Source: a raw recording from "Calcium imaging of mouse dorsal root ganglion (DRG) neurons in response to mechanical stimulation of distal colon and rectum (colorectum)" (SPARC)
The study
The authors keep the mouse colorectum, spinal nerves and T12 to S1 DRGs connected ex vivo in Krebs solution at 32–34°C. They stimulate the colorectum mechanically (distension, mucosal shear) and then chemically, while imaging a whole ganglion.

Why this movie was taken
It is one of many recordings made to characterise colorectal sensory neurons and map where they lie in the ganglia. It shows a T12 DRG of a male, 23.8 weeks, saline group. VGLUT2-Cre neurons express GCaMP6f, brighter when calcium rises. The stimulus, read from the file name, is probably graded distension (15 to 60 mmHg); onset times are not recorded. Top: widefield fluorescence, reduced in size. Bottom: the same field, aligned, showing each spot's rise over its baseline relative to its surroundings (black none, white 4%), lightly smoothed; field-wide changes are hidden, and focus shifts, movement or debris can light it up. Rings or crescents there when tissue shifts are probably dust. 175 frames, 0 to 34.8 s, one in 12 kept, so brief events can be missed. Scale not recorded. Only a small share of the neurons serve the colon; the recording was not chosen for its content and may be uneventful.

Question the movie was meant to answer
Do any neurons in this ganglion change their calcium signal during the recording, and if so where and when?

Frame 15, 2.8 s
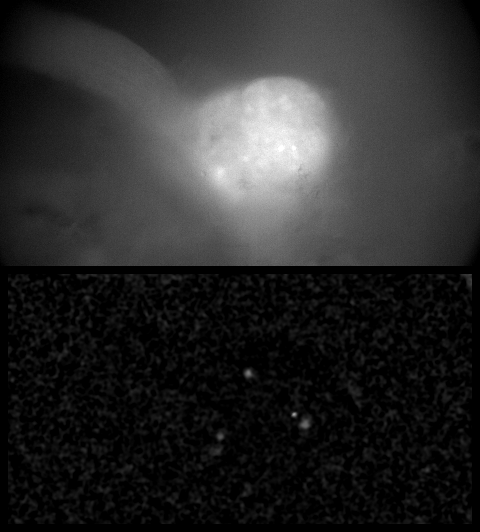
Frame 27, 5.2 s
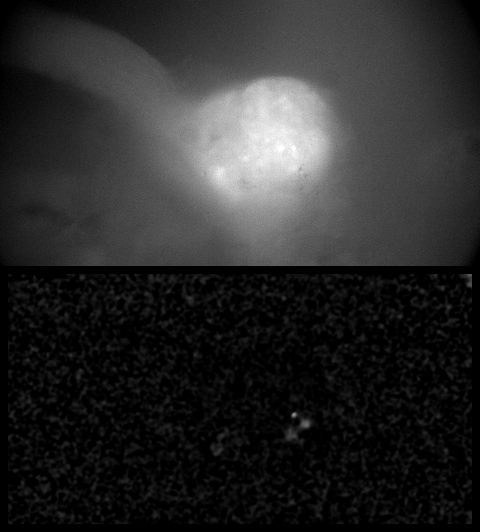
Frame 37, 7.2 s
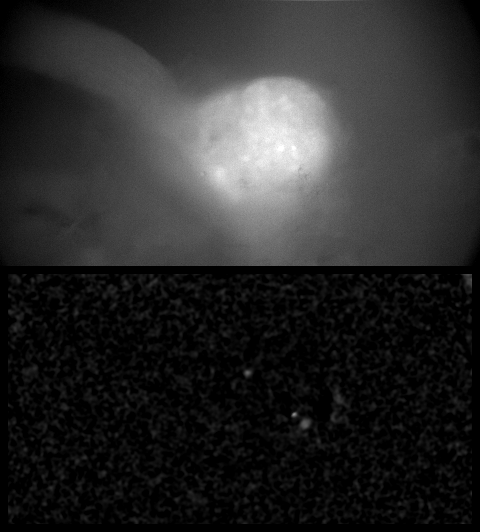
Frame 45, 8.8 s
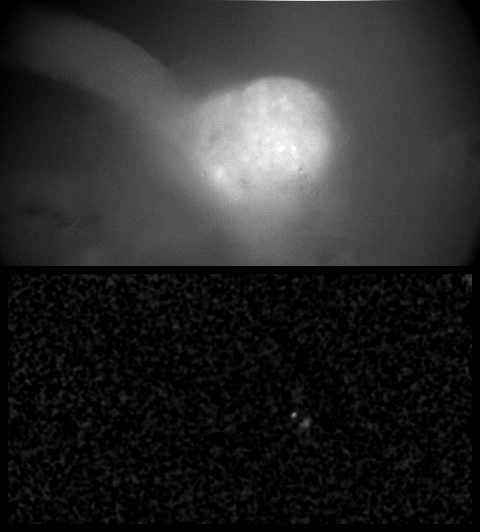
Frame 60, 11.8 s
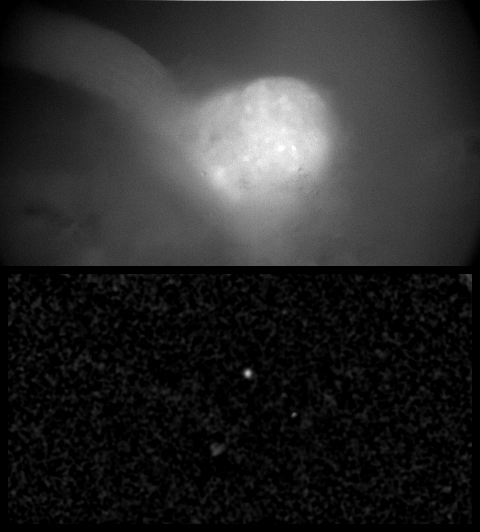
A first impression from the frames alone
One neuron bursts repeatedly, its first three calcium events growing, then two small ones follow and it stays silent. Frames and notes: one fixed, compact soma rises from about 2.2, 6.0, 11.2 and 16.0 s. The first three events get larger and longer, and the third is near the map's ceiling. Two small peaks follow at 16.4 and 17.4 s, then nothing visible for the last 16 s. Established: spikes invading a DRG soma open calcium channels, so larger events usually mean more spikes. Inference: a build-up followed by shutdown could be an intrinsic bursting episode with slow inactivation, a response to rising pressure steps, or an afferent driven by gut contractions. The uneven spacing and small last events fit a clean pressure staircase poorly.

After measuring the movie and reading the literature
One sensory neuron fires unevenly, then goes quiet
In a ganglion that was probably recorded while the gut was being stretched in steps, one nerve cell gave several calcium signals that grew, faded and stopped after about 19 seconds; the signals are real, but this single episode cannot show whether the stretch, gut movement or the cell itself caused the pattern.

The tests that would settle the cause (pressure log, full-rate trace, repeat distension, nerve cut, contraction block) cannot be run here. What follows is a well-measured event in one cell with an untested cause.

Sensory neurons serving the colon often fire only a few spikes over seconds, and each spike briefly raises soma calcium. When spikes come faster than calcium clears, signals add up. This may explain the growth, but spikes were not recorded.

The cell is real. In the deposited fluorescence one fixed soma-sized spot rises by 3.6, 4.4 and 7.75%, then 3.5 and 3.2%, at 11 to 26 times noise; none of 200 control patches exceeds 1.5%. The growth holds in 12 of 12 region choices. Sampling one frame in 12 keeps at least 94% of a modelled single-spike transient, so excerpting did not create it. The trace correlates 0.42 with a residual sideways shift, but that shift is sub-pixel and comes after the third event has begun.

The description needs adjusting: the first three events are compound and the last two ride on the third's decay, so this reads as one train speeding up, slowing and stopping. The smallest events match the 3 to 3.5% this laboratory reports for one action potential.

Two results went against my first reading. Firing at a constant random rate would rarely put all peaks in the first half (p = 0.004 for eight peaks, 0.04 allowing for ten cells, but 0.31 for five events), so the rate probably changed. And the movement grid I inferred, with jumps every 6.2 s, does not time this cell's onsets (p = 0.15), whereas a grid of about 5 s, the published step, does (p = 0.01 to 0.03, chosen afterwards). A staircase response is therefore a serious rival, although the first event precedes the first jump and the cell is silent later.

Silence is not general: of ten active regions, three including this one are quiet after 20 s and six are active. The same soma is silent in the shear movie, where a neighbour is active. The sequence appears in none of five other movies; irregular multi-peak cells appear in one of four other distension movies.

The source text, as far as read, does not report it; captions suggest example traces I could not see. The nearest paper opened is a review describing bursty low-frequency colorectal afferents. What is left as new is one example in one file. Inactivation, or silencing by distension, remains possible but unshown.

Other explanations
1. Response to the pressure staircase (about 20%; raised after). For: onsets near 6.2, 11.4 and 16.2 s fit the published 5 s steps (p = 0.01-0.03, post hoc). Against: event 1 comes before the first movement jump; responses fall at the third step and are absent at the fourth; the movement grid is 6.2 s and gives p = 0.15.
2. Gut contractions (about 15%). For: muscular afferents respond to contraction, and the methods passages read mention no contraction block. Against: ganglion motion marks event 2 and falls within event 3 but not event 1, and has no dominant period; gut not imaged.
3. Intrinsic bursting with inactivation, or distension silencing an ongoing afferent (about 8% together). For: rate not constant; stops near the third jump. Against: one episode in one cell. No general silencing: of 10 active regions, 3 (A, H, J) are quiet after 20 s, 6 (B, C, D, E, F, I) are active then, and K never crosses threshold.
4. Motion, focus, dust or map processing (<2%). Against: raw traces, fixed spot, control ROIs.

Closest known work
Nearest opened: PMC6288476 (passages read), a review stating that 'low frequency' colorectal afferents recorded by Hibberd et al. 2016 tend to fire in bursts with flat distension profiles, and that muscular afferents respond to contraction. Same kind of bursty firing; Hibberd was not read. Left as new: only one thoracolumbar example that grows over three events and is silent later, in one file.
PMC7991386 (opened, most of main text): same rig, organ and sensor; no such sequence in the text read.
PMC6513768 (opened, passages): same laboratory, lumbosacral; one spike gives >3%, summation above 0.5 Hz, few spikes over seconds. Explains event size; other ganglia.
PMC5898788 (opened, passages): about 5% of DRG somata fluctuate without stimulation; unit decay about 0.7 s. In vivo, somatic, GCaMP6s.
PMC11017743 (opened, passages): spontaneous DRG transients in inflammation, stopped by lidocaine on the nerve; somatic model.
PMC3791392 (opened, passages): stretch-evoked firing of colon endings with contractions blocked; endings, not somata.

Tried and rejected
Focus, motion and saturation artefact (rejected), despite a 0.42 correlation with the x-shift. Map smoothing or 1-in-12 sampling creating the growth (rejected). Ganglion-wide co-activity (correlation with nine other regions -0.28 to 0.26). Spike counting by deconvolution (depends on tau). My own first claim that stopping is just what random firing does: weakened by a check (p = 0.004-0.05 before, 0.04-0.49 after allowing for 10 cells). My own 6.2 s step grid as an explanation of this cell's timing: not supported (p = 0.15). A contraction clock in ganglion motion: no dominant period. Grid fitted to four distension movies p = 0.021, kept only as an indirect clue.

